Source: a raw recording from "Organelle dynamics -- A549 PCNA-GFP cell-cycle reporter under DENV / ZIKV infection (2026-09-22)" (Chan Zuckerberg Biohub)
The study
Live A549 human lung adenocarcinoma cells, endogenously tagged with PCNA-GFP, were filmed uninfected or with Dengue or Zika virus at MOI 5 (28 fields per condition, one well each; 70,000 cells seeded per well) on the mantis label-free and light-sheet microscope. The collection follows the cell-cycle reporter with and without infection.

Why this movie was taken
It is one field of the uninfected control; no virus was added. Left: PCNA-GFP fluorescence (white), a reporter of DNA replication foci in S phase. Right: label-free phase of the same field, one plane. 91 frames, 30 min apart, from 3 h to 48 h after the other wells were infected; 0.227 µm per pixel. Phase was not recorded in frames 12, 27, 65, 86 and 91. Fluorescence is a projection that may not span the whole cell depth, reduced in size, at gamma 0.55 with fixed contrast; the brightest parts can saturate. Bleaching, drift and focus are uncorrected. Fields of one well can overlap. Nobody chose this field for what it shows, so it may be uneventful.

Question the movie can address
How do the level and pattern of PCNA signal, and the number, shape and behaviour of the cells, change or stay the same over 45 h without virus?

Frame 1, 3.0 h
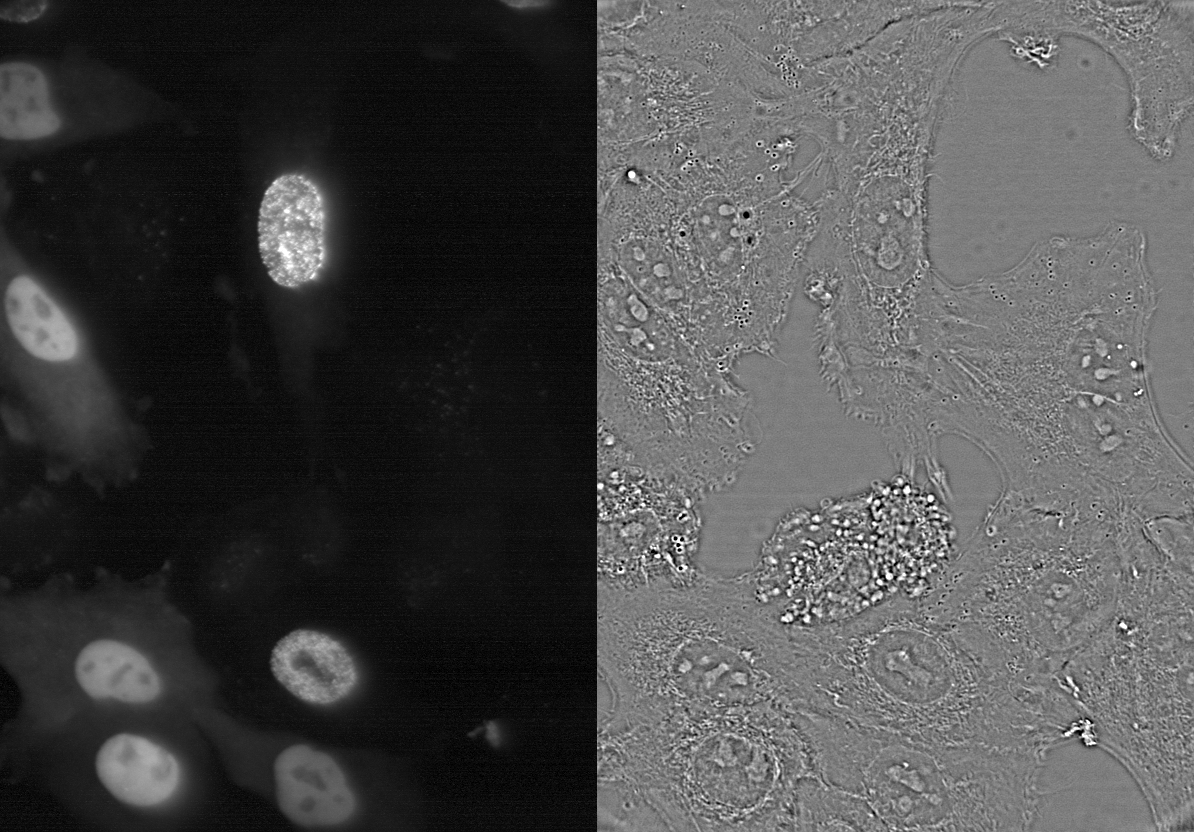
These are A549 cells, an adherent lung adenocarcinoma line, growing as a flat sheet with gaps. PCNA is the ring-shaped clamp that holds DNA polymerases on their template. Outside S phase it is spread through the nucleoplasm, and during replication it gathers into foci that, in other work, run from many fine spots early to fewer, larger ones late. The reporter therefore reads cell-cycle position in living cells, and this virus-free field shows how cycling, division and crowding proceed without infection.

The population is asynchronous. The elongated cell beside the large gap is replicating DNA: its nucleus is bright with coarse foci, some along the rim, which suggests mid-to-late S. A lower cell has a finely granular nucleus with a dark nucleolar hole, probably earlier in S. Several others hold smooth PCNA that spares the nucleoli, so they are in G1 or G2, which one frame cannot separate.

Other cells have clear nuclei and nucleoli in phase but almost no PCNA-GFP; they may be unlabelled, or have low PCNA because they are quiescent. Two cells are packed with refractile granules, perhaps lipid droplets or vesicles, and may be stressed. I see no mitotic cell. Broad, ragged edges border the gaps, leaving room to spread.

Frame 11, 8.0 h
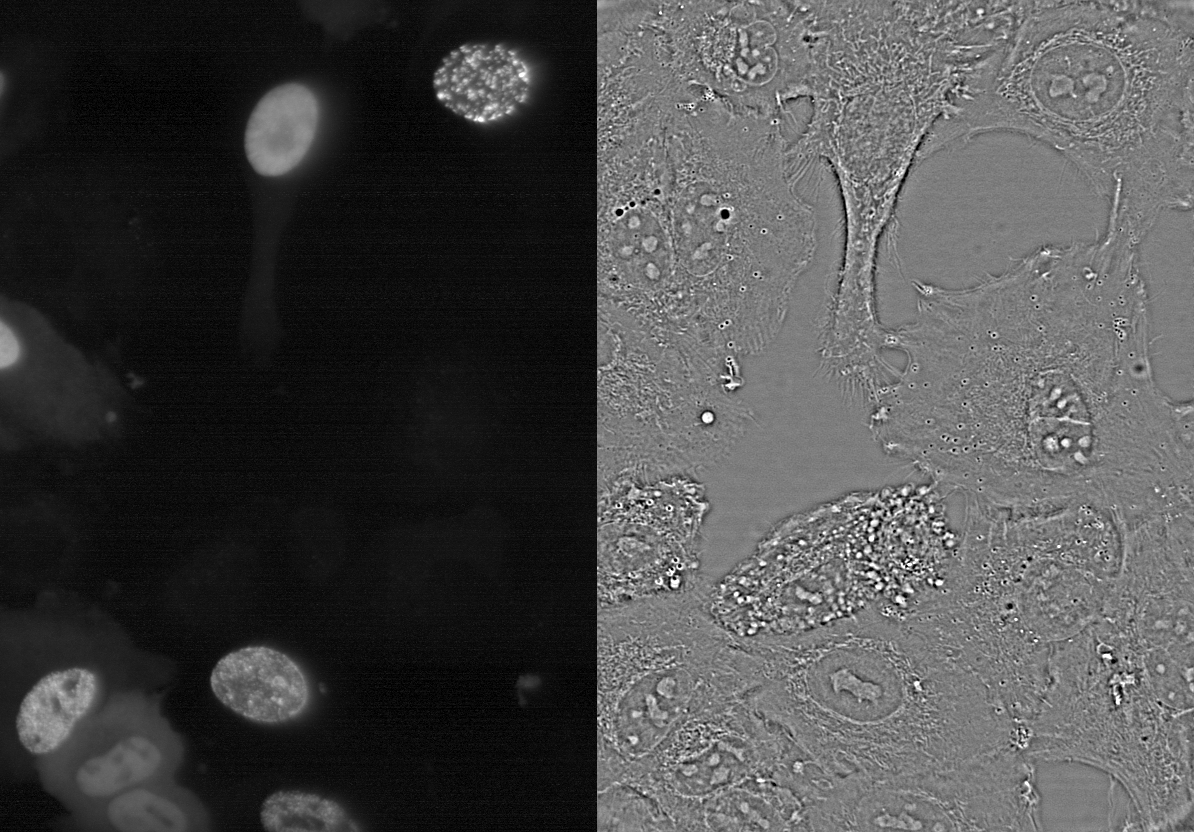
The cells are cycling briskly, and their order now settles the G1/G2 ambiguity. The elongated cell finishes replicating: its PCNA foci grow more distinct until 4.5 h, thin out at 5.0 h and are gone by 5.5 h as the clamps come off completed DNA, so its smooth nucleus is now G2. By 8.0 h its nucleoli exclude PCNA less and its body has narrowed to a stalk; it may be nearing mitosis, though migration or focus could also explain this.

The lowest smooth nucleus was in G2: by 3.5 h that cell is a mitotic body full of diffuse PCNA, and by 4.0 h it has become two compact bodies, which then flatten into daughters with dim nuclei and fairly bright cytoplasm. Its upper neighbour was in G1, since clear foci appear at 5.0 h; another nearby smooth nucleus acquires foci by 6.5 h. The finely granular nucleus turns patchier, and a cell moving in from the top edge goes from fine to coarse foci, both advancing through S. The granule-packed cells persist, arguing against imminent death.

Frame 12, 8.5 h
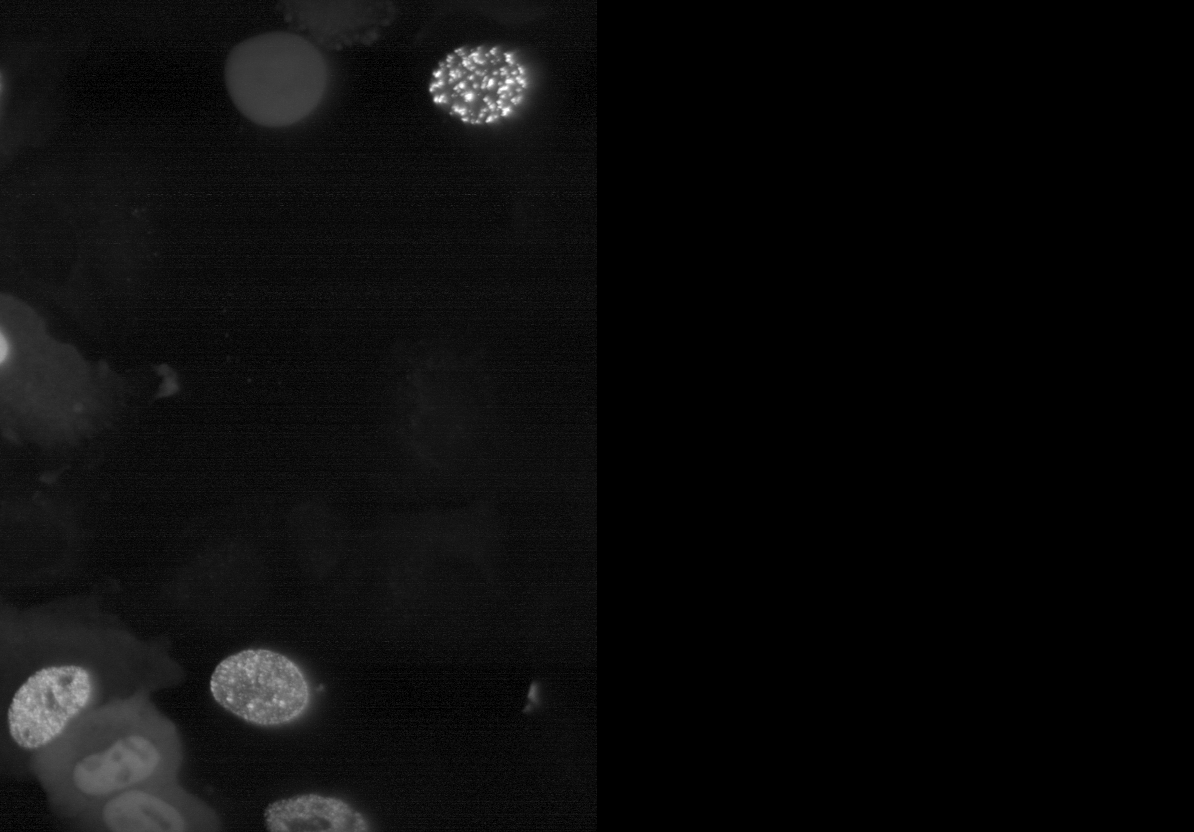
The elongated cell has entered mitosis, confirming the earlier suspicion. Within 30 minutes its stalk has retracted and its bright oval nucleus has been replaced by a larger, dimmer, nearly uniform disc of PCNA. Nuclear envelope breakdown best explains this: the PCNA held in the nucleus mixes with the cytoplasm as the cell rounds up, so the lower brightness probably reflects dilution rather than loss of protein. With its last few foci at 5.0 h and none by 5.5 h, its G2 lasted about 3 h. I see no distinct dark chromosome plate and phase was not recorded here, so the mitotic stage is unclear; the cell has not visibly divided.

Its upper neighbour keeps replicating, with foci now larger and brighter, consistent with progress toward late S. The granular nucleus lower down still has patches and a bright rim, fitting mid S, and the adjacent nuclei remain finely granular. The two daughters born at 4.0 h still have dim, smooth nuclei without foci, as expected in G1.

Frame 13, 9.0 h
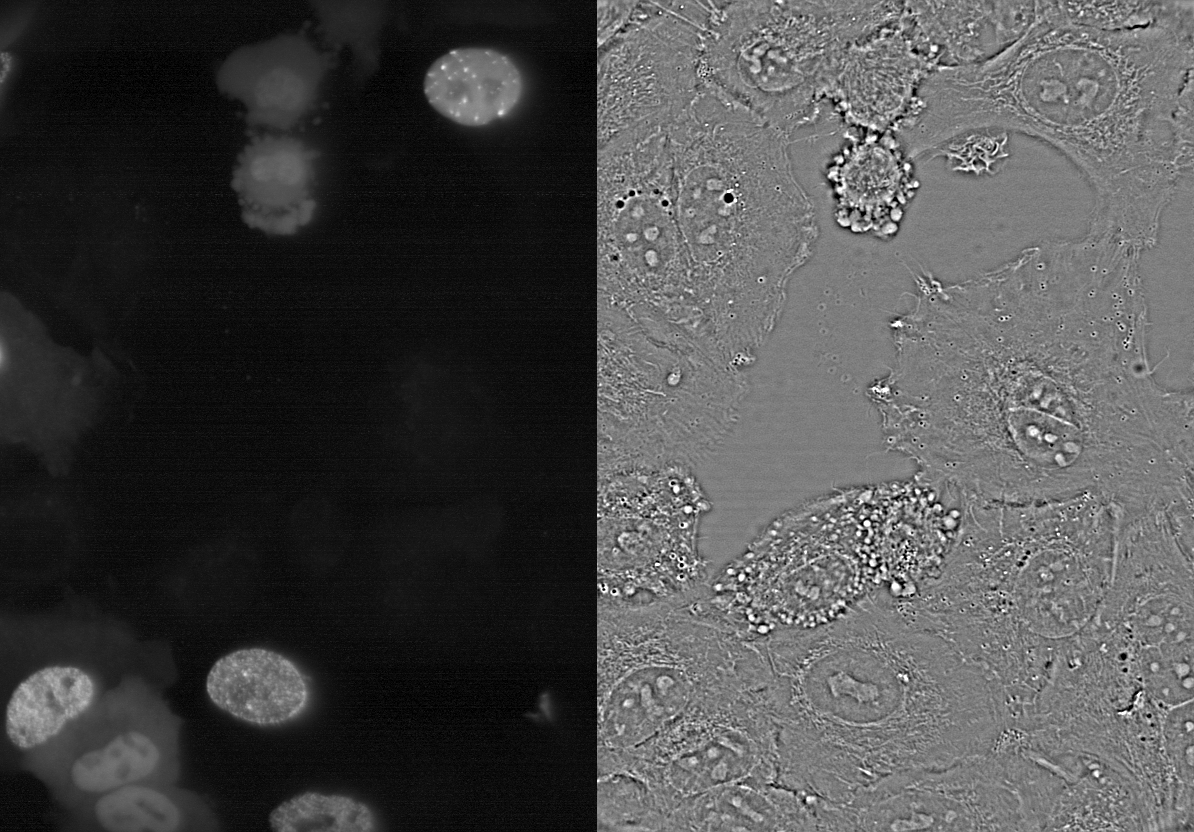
The rounded cell has completed anaphase and divided, settling the earlier doubt about its stage: the uniform disc was a mitotic cell no more than about 30 minutes from separating. Its two daughters lie one above the other along the gap. Each has a faint central PCNA zone brighter than its cytoplasm, probably nuclear envelopes re-forming and importing the clamp again, while much of it is still cytoplasmic. The lower daughter is compact and ringed with blebs, which in other cells reflect cortical contraction late in division and during respreading; the upper one is already broader and flatter.

The upper neighbour is near the end of S phase. Its dense, bright foci have given way to a few spots, some along the rim, over smooth PCNA, as expected when most clamps are unloaded and only the last regions still replicate. This took one 30-minute interval. The lower granular nuclei remain in S, and the daughters born at 4.0 h still show no foci.

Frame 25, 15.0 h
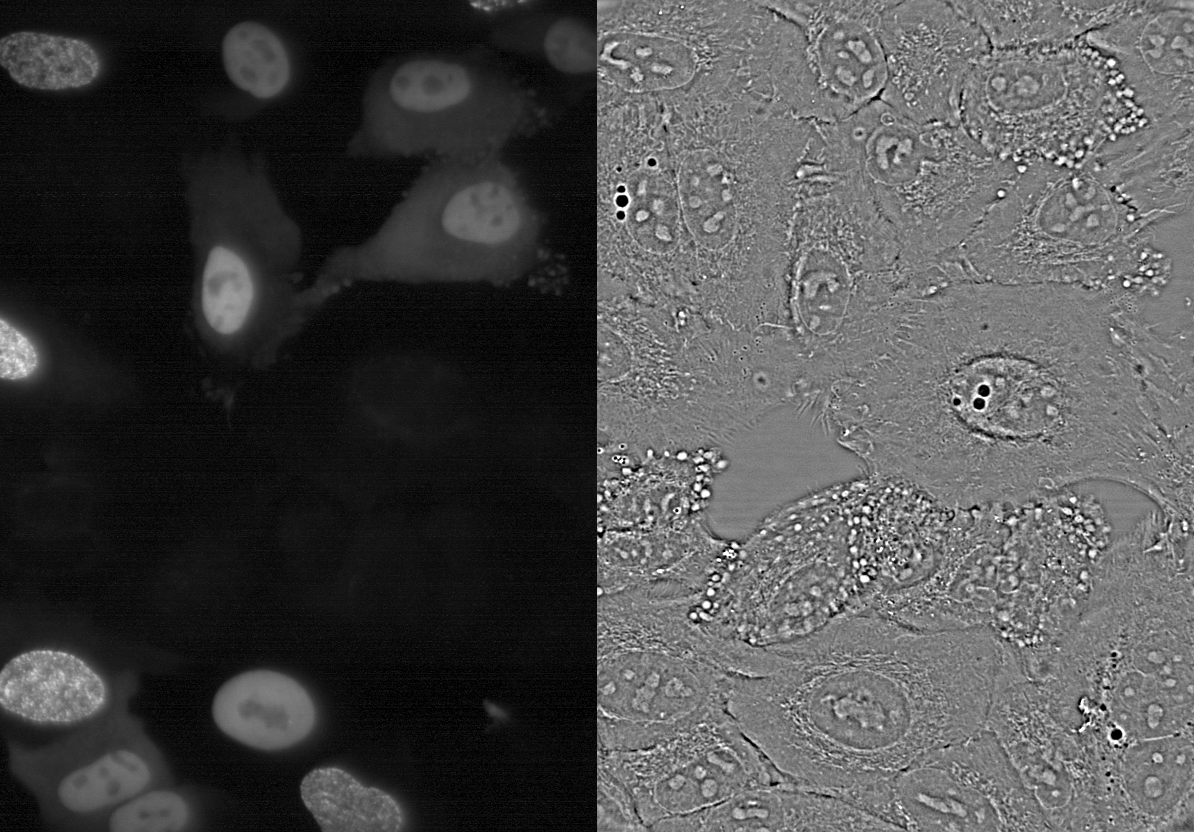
The population keeps dividing and is now filling the gap. The late-S neighbour has unloaded its last PCNA clamps by 9.5 h, is a rounded, uniform mitotic disc at 11.0 h and has divided by 11.5 h, so its G2 lasted only about 1.5 h. Early G1 cells beside the gap crawl and spread over the next hours, their PCNA growing brighter in the nucleus than in the cytoplasm, as expected from continuing import. Bare substrate falls from about 9% of the field at 9.0 h to under 2% at 15.0 h, and the largest opening closes. None of these cells shows foci yet, nor do the daughters born at 4.0 h, now 11 h old.

The middle lower nucleus completes the S-phase sequence: fine foci coarsen into large clumps by 13.0 h, dwindle to a few at 14.0 h, then vanish into smooth G2. Its left neighbour still replicates.

Two nearly PCNA-negative cells round up at 13.0 h, one on retraction fibres; each is two bodies at 13.5 h and has reflattened by 14.0 h, so both divided. This weakens my suggestion that such cells are quiescent. Granules also edge these and other recent dividers, so they may be post-mitotic blebs or vesicles rather than stress.

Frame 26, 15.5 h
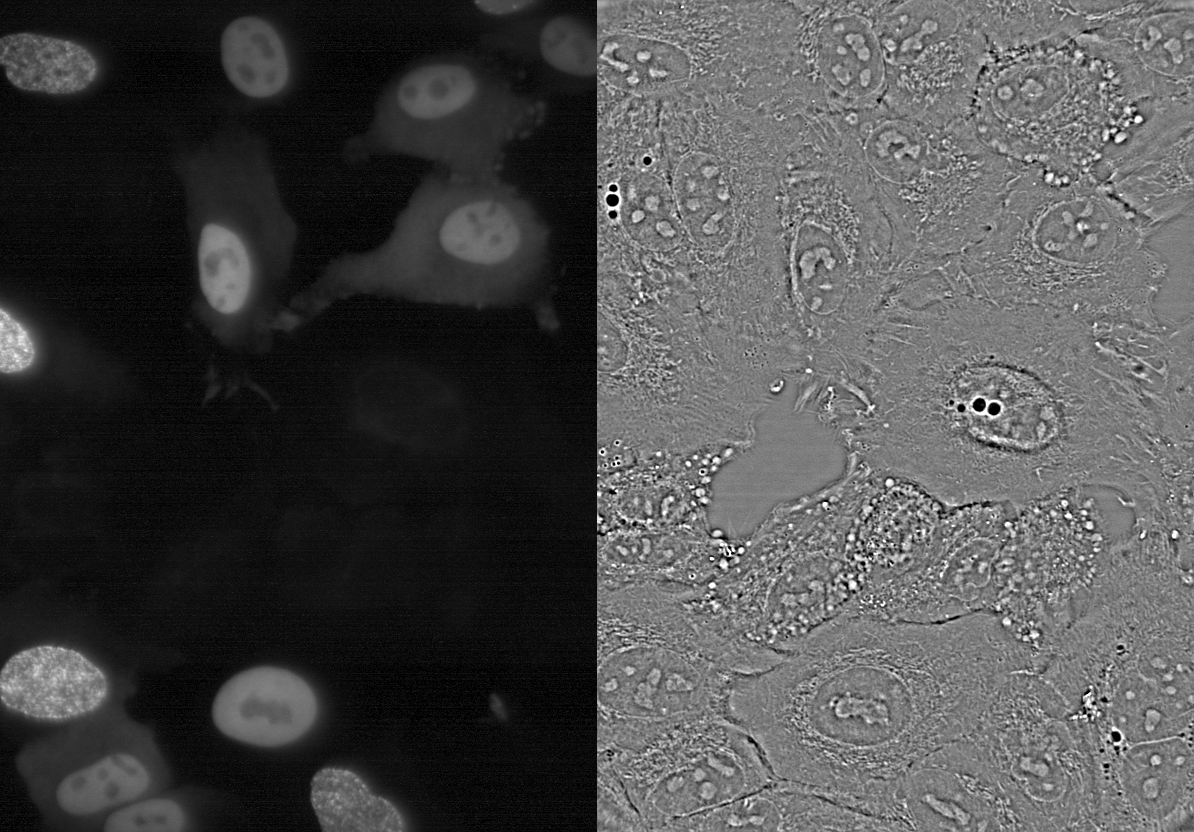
The early G1 cells above the gap remain motile while still not replicating: their nuclei keep smooth PCNA, and the clamp is still partly cytoplasmic. Each is remodelling its edges. The left cell's nucleus moves away from the gap, and its lower end now carries several forked, thin processes. These are probably retraction fibres or exploratory protrusions, which one interval cannot separate. Its right neighbour still holds a long tail toward it, while the cluster of small blobs at its far corner has become a single stubby process. Granules also thin out along the granule-rich cells below as they look flatter, which favours transient blebs or vesicles over lasting stress, though focus may contribute.

The gap persists, only slightly smaller than half an hour ago, and a small bare patch at the right-hand side that was already open at 15.0 h stays open, so filling is gradual rather than complete.

The middle lower nucleus remains in smooth G2, and its left neighbour is still in S with numerous foci. I see no new division.

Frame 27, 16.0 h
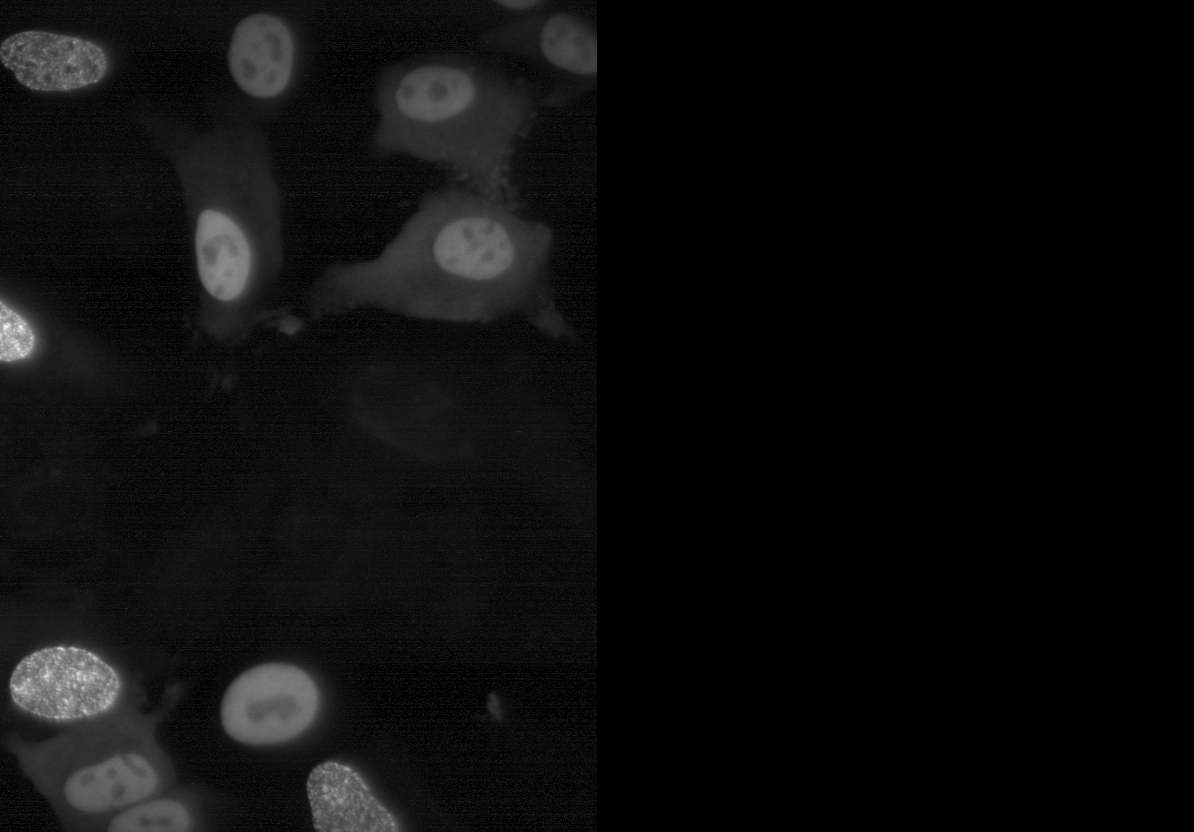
The early G1 cell on the left is crawling away from the gap, and its forked processes now look mainly like retraction fibres. Most have been withdrawn or lost, leaving faint remnants below the cell body, while the nucleus follows away from the gap and a thin extension appears at the opposite end. This fits rear detachment coupled to protrusion at a new front. Its right neighbour shortens its long tail; a small PCNA-containing blob remains between the two cells, perhaps a detached or still-tethered piece of cytoplasm. That neighbour's far process stays extended, so it is not simply contracting all over.

Cell-cycle states hold. These G1 nuclei remain smooth without foci, and the middle lower nucleus is still in G2, with an intact outline and dark nucleolar region. Its left neighbour and the nucleus at the bottom edge keep many replication foci. No PCNA-bright cell has entered mitosis. Without phase, gap closure and the nearly PCNA-negative cells cannot be assessed.

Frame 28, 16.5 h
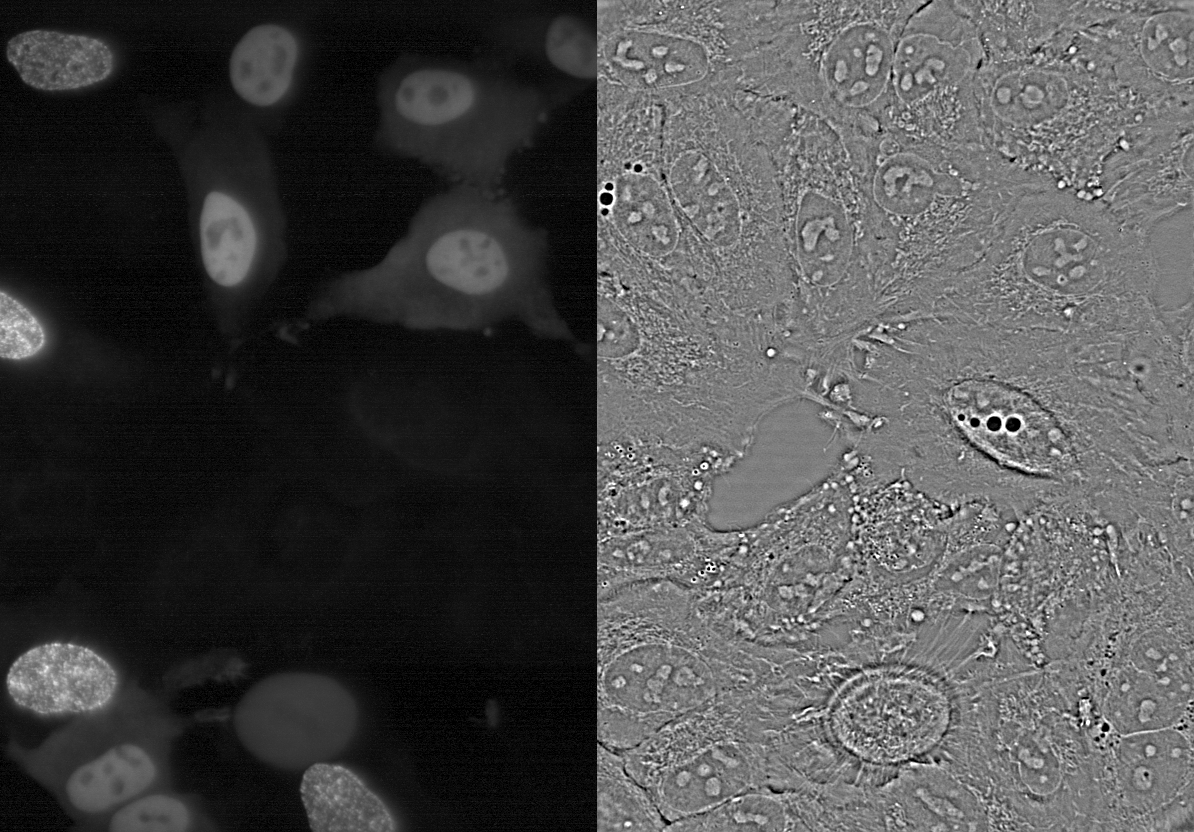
The middle lower cell has entered mitosis. Its bright G2 nucleus, still with a dark nucleolar region at 16.0 h, has become a larger, dimmer, nearly uniform PCNA disc, so the nuclear envelope has broken down and the clamp has mixed with the cytoplasm. Phase supports this: the cell is rounded, its nucleoli are no longer distinct, and it is ringed by radial retraction fibres that probably keep it anchored to its old footprint. A faint dimmer band across the disc may be chromosomes excluding PCNA, but the stage is uncertain. Counting from its last few foci at 14.0 h, its G2 lasted about 2 h, between the roughly 3 h and 1.5 h of the two cells timed before it.

Beside it, a faint, ruffled PCNA-containing patch has spread, probably a protrusion of the adjacent G1 cell, or cytoplasm left by the rounding cell.

The left upper G1 cell keeps moving away from the gap, which remains open. Its nucleus and the other G1 nuclei lack foci, while the S-phase nuclei keep replicating. In a broad, flat, nearly PCNA-negative cell, the droplet-bearing nuclear region has become a sharper, more elongated lens, for unclear reasons.

